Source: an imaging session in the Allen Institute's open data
# A visual cortex ruled by its own mouse: lost pictures, reversed responses and little sign of prediction

Fifty-six times in 74 minutes, a small group of neurons scattered through two visual areas of this mouse fired together. No stimulus accounted for the bursts. Each lasted about half a second, and as it began, the other neurons' signal about the screen briefly fell by half. A plausible guess is that the mouse was grooming and covered or closed its eye.

The experiment was built to ask whether visual cortex learns a repeating sequence and signals when it is broken. The evidence for that was thin. The animal's own actions mattered far more. Running reversed the sign of the first response to a grating, pushed shallow and deep neurons in opposite directions, and lifted one area steadily while the other faltered.

## The circuit and the experiment

Primary visual cortex (V1) receives the image from the thalamus and passes it to higher areas, including its neighbour, the lateromedial area (LM). Two-photon imaging followed 2,125 neurons in a five-month-old female mouse, 1,195 in V1 and 930 in LM. Each area was sampled about 11 times a second at four depths, logged as roughly 66, 200, 315 and 385 µm. The shallowest planes were already full of cell bodies, so the true depths may be greater and layers cannot be assigned firmly.

Excitatory and inhibitory neurons alike carried a calcium indicator, jGCaMP8s, tethered in the cell body. Activity is given as percentage change in fluorescence (ΔF/F). Responses began within about 0.1 s of a stimulus, and no neuron appeared to be duplicated between planes.

The head-fixed mouse had no task and moved on its wheel for 70% of the session, which was labelled the first of its series. For 28 minutes it watched a cycle of four drifting gratings, with directions 90°, 45°, 0° and 45°, followed by a grey pause. Each item lasted 0.27 s. In 140 of the 1,248 cycles the third item was replaced by 90°, 45°, grey or a pulse of light. Other blocks showed gratings in random order, a repeated abstract movie, and small patches on a grey screen.

The ordinary visual properties were in place. Seventy per cent of neurons distinguished between grating directions, and 80% responded reproducibly to the movie. The V1 and LM populations viewed parts of the screen roughly 30° apart. No pupil or eye recording was available, so everything said below about the eye is inference. Coloured bands around the curves are standard errors across trials or events.

## 1. A small ensemble fires when the picture drops out

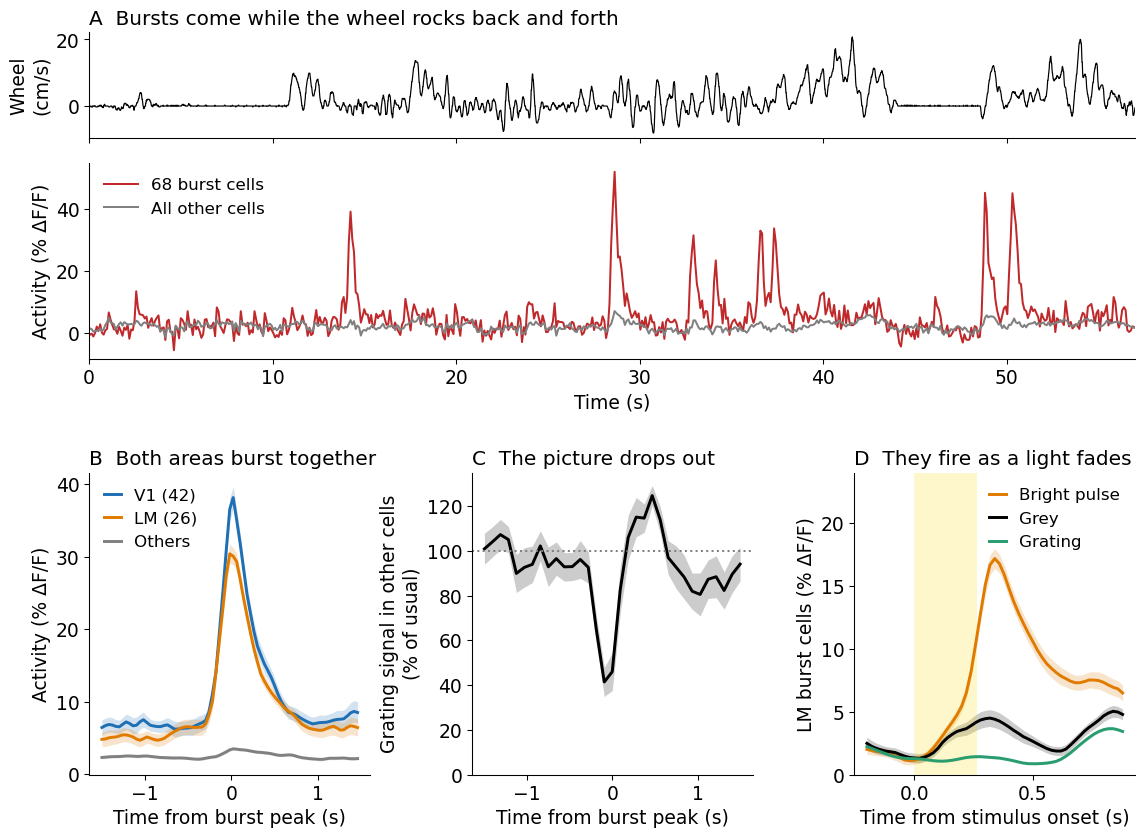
The bursts belonged mainly to 68 neurons, 3% of the population: 42 in V1 and 26 in LM, with members in all eight planes. Their mean activity jumped from 6% to 35% ΔF/F, and the two areas peaked within one imaging frame of each other (panels A and B). The median member gave 2.6% ΔF/F to its best grating direction, much like other neurons, but 16% to a burst. Much the same cells took part throughout, since the pattern in the first 25 minutes correlated at 0.65 with the pattern later on.

The bursts clustered in 17 episodes and went with a distinctive behaviour, in which the wheel rocked back and forth. Rocking filled 6% of the session but held 38 of the 56 bursts. Sustained fast running filled half the session and held three. None came while the wheel was completely still.

Meanwhile the other neurons followed the screen poorly. During the sequence, the strength of their stimulus-specific activity pattern fell to 44% of normal for about 0.2 s and then recovered (panel C). It fell in 23 of 24 bursts. Sixteen bursts in other grating blocks showed the same drop, to 49%, though not the overshoot afterwards. Rocking without a burst left the pattern at 98%.

A jolt of the brain is an unlikely cause. Movement through the focal plane should brighten and dim cells in similar numbers. Here 68 brightened strongly, four dimmed as much, and the median cell changed by less than 0.5%.

The probable cause is a brief interruption of the retinal image, by a paw or an eyelid. In human early visual cortex, blinks and blank video frames cause a similar drop in activity followed by an overshoot (eLife 2016, PMC5102580). Here the drop was not uniform: a sparse set of cells fired hard while the others lost the picture. Grooming itself is a guess, and a large eye movement could also disrupt the image.

## 2. Deep LM responds as the screen dims, using some of the same cells

One of the four substitutions offered an independent test. It was listed as a halt of the grating, but its settings specified no stripes, so the whole screen brightened and faded over a quarter of a second. A faint trace of screen light in the microscope confirmed this and peaked at about 0.14 s.

With that stray light removed, 44 neurons responded more to the pulse than to either grey or the usual grating. Forty were in LM. In the two deepest planes they made up 7.5% of LM cells and 0.7% of V1 cells. Most were late: the median cell peaked at 0.33 s and was halfway there at 0.24 s, against 0.14 s for ordinary grating responses. That timing fits a response to the fading better than to the brightening.

Twelve of the 44 were also burst cells, where chance would give one or two. As a group, the LM burst cells rose from 1.6% to 17% ΔF/F after the pulse (panel D). A grey gap followed by the same next grating took them only to about 5%.

Deep LM therefore probably contains neurons driven by wide-field dimming, which a paw or eyelid would also cause. This cannot be the whole account of the bursts, because nearly all the V1 burst cells failed to qualify as pulse responders. They may need the moving edge of a lid or paw, or a motor signal. The pulse was also always a rare event, so dimming and surprise cannot be fully separated.

## 3. At rest, a grating briefly lowers the activity of V1

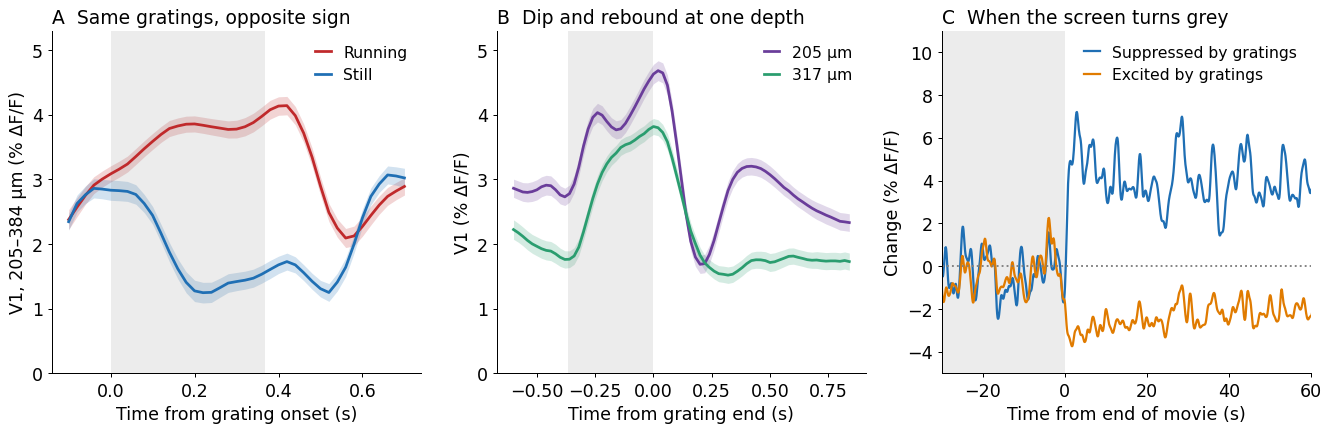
A full-screen, high-contrast grating is usually thought of as a strong stimulus. In the resting mouse its first effect on V1 was negative. Across the 869 neurons of the three deeper planes, mean activity fell from 2.8% ΔF/F in the preceding grey gap to 1.5% during the grating. When the mouse ran, the same gratings raised it from 2.9% to 3.9% (panel A, where shading marks the stimulus). Both kinds of trial came from the same six minutes, so slow drift is an unlikely cause.

Averaged over directions, 38% of these neurons were significantly lowered at rest and 4% raised. During running, 11% were lowered and 27% raised. Subtracting all the background glow from surrounding tissue roughly halved the effects but kept both signs. The few blank trials at rest also gave higher activity than gratings did. Estimates of spiking, however, showed only a missing rise at rest.

The fall did not last, and the end of a grating caused one too. In the repeating sequence, resting V1 dropped from about 2.5% to 0.4% ΔF/F both when the gratings began and when they stopped, recovering within 0.4 s. Over the whole cycle, gratings gave slightly more activity than the pause (2.0% against 1.5%).

Less activity did not mean that V1 had stopped seeing. Its population identified which of 14 directions had been shown on 91% of held-out resting trials, against 99% of running trials.

An abrupt, screen-wide change probably recruits a wave of inhibition that outweighs excitation at rest. Surround suppression, by which large stimuli reduce a neuron's response, may contribute, since locomotion is known to weaken it in mouse V1 (Ayaz and colleagues, 2013, PMC3661981).

## 4. Some neurons prefer an empty screen

With both behavioural states pooled, 291 neurons (14%) were less active during gratings than during blanks, and 514 (24%) were more active. Suppressed cells were scarce in the shallowest planes (5–8%) and commonest in LM at 312 µm (24%). The property was fairly stable: 77% of them were again below their blank level in a later block, compared with 35% of other cells.

These cells marked a change of scene. On the one occasion when the movie gave way to a grey screen with a small patch, they rose within about a second and stayed 4.1% ΔF/F higher over the first minute (panel C). The grating-excited cells fell by 2.3%, and the remaining cells did not change on average. The rise persisted in the second minute, when running speed was close to its earlier level, and had faded to 1% by the fifth, partly because the whole population dimmed. Removing the picture thus handed activity from one population to another.

The end of a single grating had its own signature in V1 at 205 µm (panel B, recorded during running). Activity fell from 4.6% to 1.7% ΔF/F within 0.2 s, well below its pre-stimulus level of 2.9%. It then rebounded to 3.2% at 0.42 s. The plane at 317 µm simply returned to about its baseline.

Inhibition that briefly outlasts excitation would produce such a dip and rebound. The lasting preference for grey probably reflects release from stimulus-driven inhibition. Interneurons expressing the peptide VIP are known to be suppressed by high-contrast gratings (eLife 2020, PMC7591255) and may be among these cells, but cell types could not be identified here.

## 5. Running quiets the top of the cortex and lifts the depths

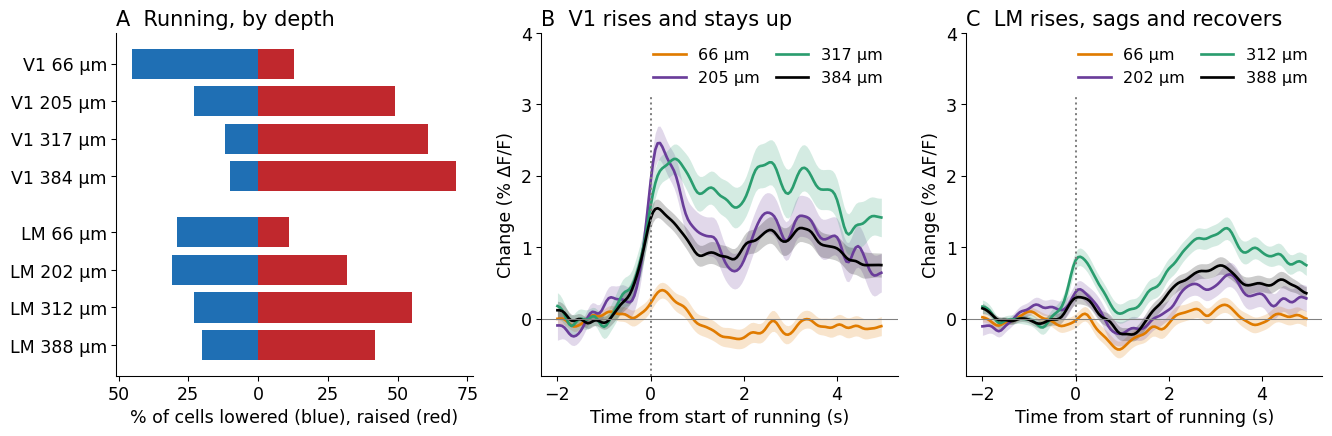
During the repeating sequence the stimulus was almost constant, so the effect of running stands out. In V1 it depended on depth (panel A). From the shallowest plane to the deepest, running raised the activity of 13%, 49%, 61% and 71% of neurons. It lowered the activity of 45%, 23%, 12% and 10%. Chance would give about 2.5% in each direction. Mean activity at 317 µm more than doubled, while at 66 µm it fell by about a sixth.

LM showed a weaker version, with 11% of the shallowest cells raised and 42–55% of those in the two deepest planes. Background glow inflates the deep figures. With all of it subtracted, the V1 gradient became a step: 13% were raised in the top plane and 40–52% in each plane below.

Acetylcholine is a plausible contributor. Cholinergic axons in visual cortex signal locomotion, and stimulating them enhances responses in layer 5 but not in layer 2/3 (Yogesh and Keller, 2024, PMC11281783). That may explain the deepest gain, but not the one at 205 µm, which probably lies above layer 5. The shallow loss also needs something more, perhaps inhibition recruited by the livelier cells below. Arousal and movement cannot be told apart in this session.

## 6. LM sags a second after the mouse sets off

The mouse broke into a run from stillness 84 times, and both areas responded at once. The three deeper V1 planes began to rise a few tenths of a second before the wheel picked up speed, reaching 1.9% ΔF/F above rest at the start (panel B). The matching LM planes rose at the same moment, by 0.5% (panel C).

About a second into the run, V1 had eased to 1.5 ± 0.2% while LM was back at its resting level (0.0 ± 0.1%). V1 exceeded LM on 77 of the 84 starts. LM climbed again at around two seconds, reaching 0.7% above rest between 2.5 and 4 s.

The sag concealed a wave of suppression. One second into a run, 37% of all LM neurons were significantly below their resting level, compared with 15% in V1. Two seconds later the figures were 14% and 10%. The sag survived removal of background glow. In estimates of spiking, LM lost more than half its initial rise but stayed above rest, so the sag is more certain than its depth.

Steady running is known to affect higher visual areas differently from V1 (Nature Communications 2022, PMC8967903). One guess is that starting to move triggers excitation and then brief inhibition in both areas, enough to cancel the weaker excitation of LM. Because the two populations viewed different parts of the screen, the difference might also reflect position in the visual field.

## 7. Most neurons report the grating, whether or not it was expected

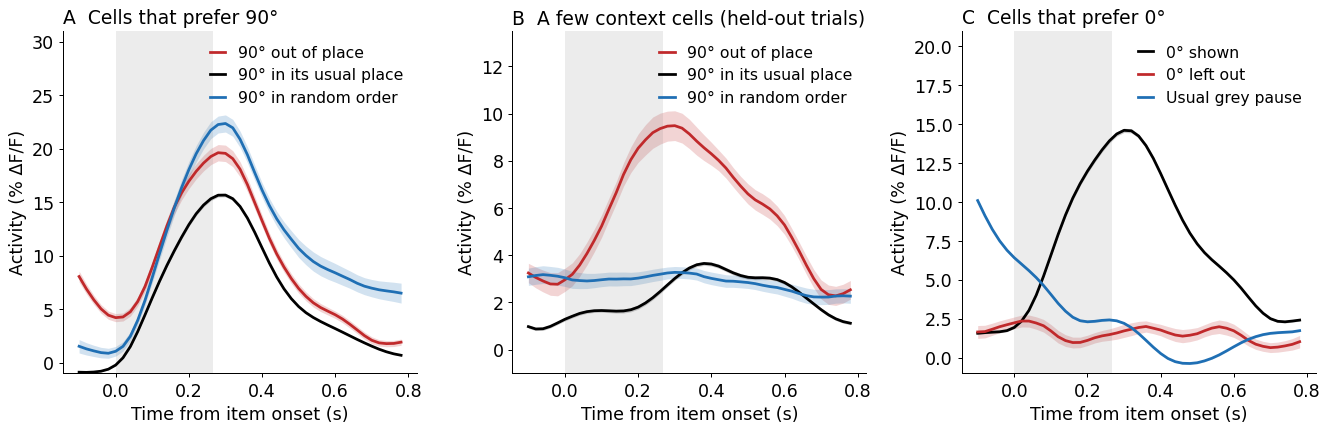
If the cortex had learned the sequence, a misplaced grating should evoke an unusually large response. Eighty neurons that preferred 90° gave 15.3% ΔF/F when that grating intruded in third place, against 11.8% in its usual first place (panel A). But they gave 16.6% to the same grating in a later random stream, where there was no order to violate. The intruder also failed to beat the random stream within resting trials (13.6% against 13.8%) and within moving trials (17.4% against 18.2%). Its advantage over the usual first item is probably due to leftover signal and to the different stimulus that came just before.

Nor did the cortex fill in a missing item. The 81 neurons that preferred 0° gave 12% ΔF/F when it was shown and 1.5% when it was left out (panel C). Only five neurons responded more to the omission than to the usual grating, the usual pause and a random blank. Only five passed a comparable test for the 45° substitution. No substitution measurably changed running speed.

Repetition wore responses down early, and mainly for 45°, which came twice per cycle. At similar running speeds, cells preferring it fell from 17% to 10% ΔF/F within four minutes, while 90° and 0° cells lost about a tenth. Over the whole block, tuned responses instead grew, from 6.8% to 8.1% at rest between the first and last thirds. The growth was not specific to the sequence. In test gratings shown before and after it, responses rose about 1.5-fold for repeated and other directions alike. The mouse ran faster afterwards, but a 1.35-fold rise remained at matched speeds, so its cause is uncertain.

Other work found elevated responses to an omitted sequence element after four days of training, and none to substitutions (Knudstrup, Martinez and Gavornik, 2024 preprint, PMC10849505). Half an hour may be too short for such learning.

## 8. Two per cent of neurons single out the misplaced grating

There was one real exception. Forty-four neurons, 22 in each area, responded more to the misplaced 90° grating than to the item it replaced, to 90° in its usual place, or to 90° in random order. They were not burst cells. Neurons picked in this way from half the trials gave 8.2% ΔF/F on the other half, against 2.6% and 3.1% for the two other presentations of 90° (panel B).

The response was the same at rest and in motion. It was not a general alarm: these cells ignored the other three substitutions, and most preferred directions near 90° or its opposite. The step from 45° to 90° did not drive them in the random stream, although that step occurred there only five times.

These could be specific prediction-error neurons. Unexpected orientations are known to enhance tuned responses in mouse V1 (Nature Communications 2023, PMC9981605). Counting only cells whose activity rose during the item, 27 singled out the misplaced 90°, against about five or fewer for any expected item. But 23 singled out 90° in the random stream, so such selectivity does not require a violation. The response was already full-sized at the first misplaced 90°, about 120 cycles in, so no learning could be observed. Adaptation and lingering inhibition could produce such cells without any expectation.

## What this session suggests

In this one mouse, the onset of a grating could raise or lower the activity of V1 depending on whether the animal was running, and the effect of running depended on depth, area and time since the first step. Both areas also held cells for the absence of a picture: a large group that stayed active for minutes on a nearly blank screen, and a small one that fired when vision was apparently interrupted. Beside these effects, a broken sequence left a small and ambiguous mark.

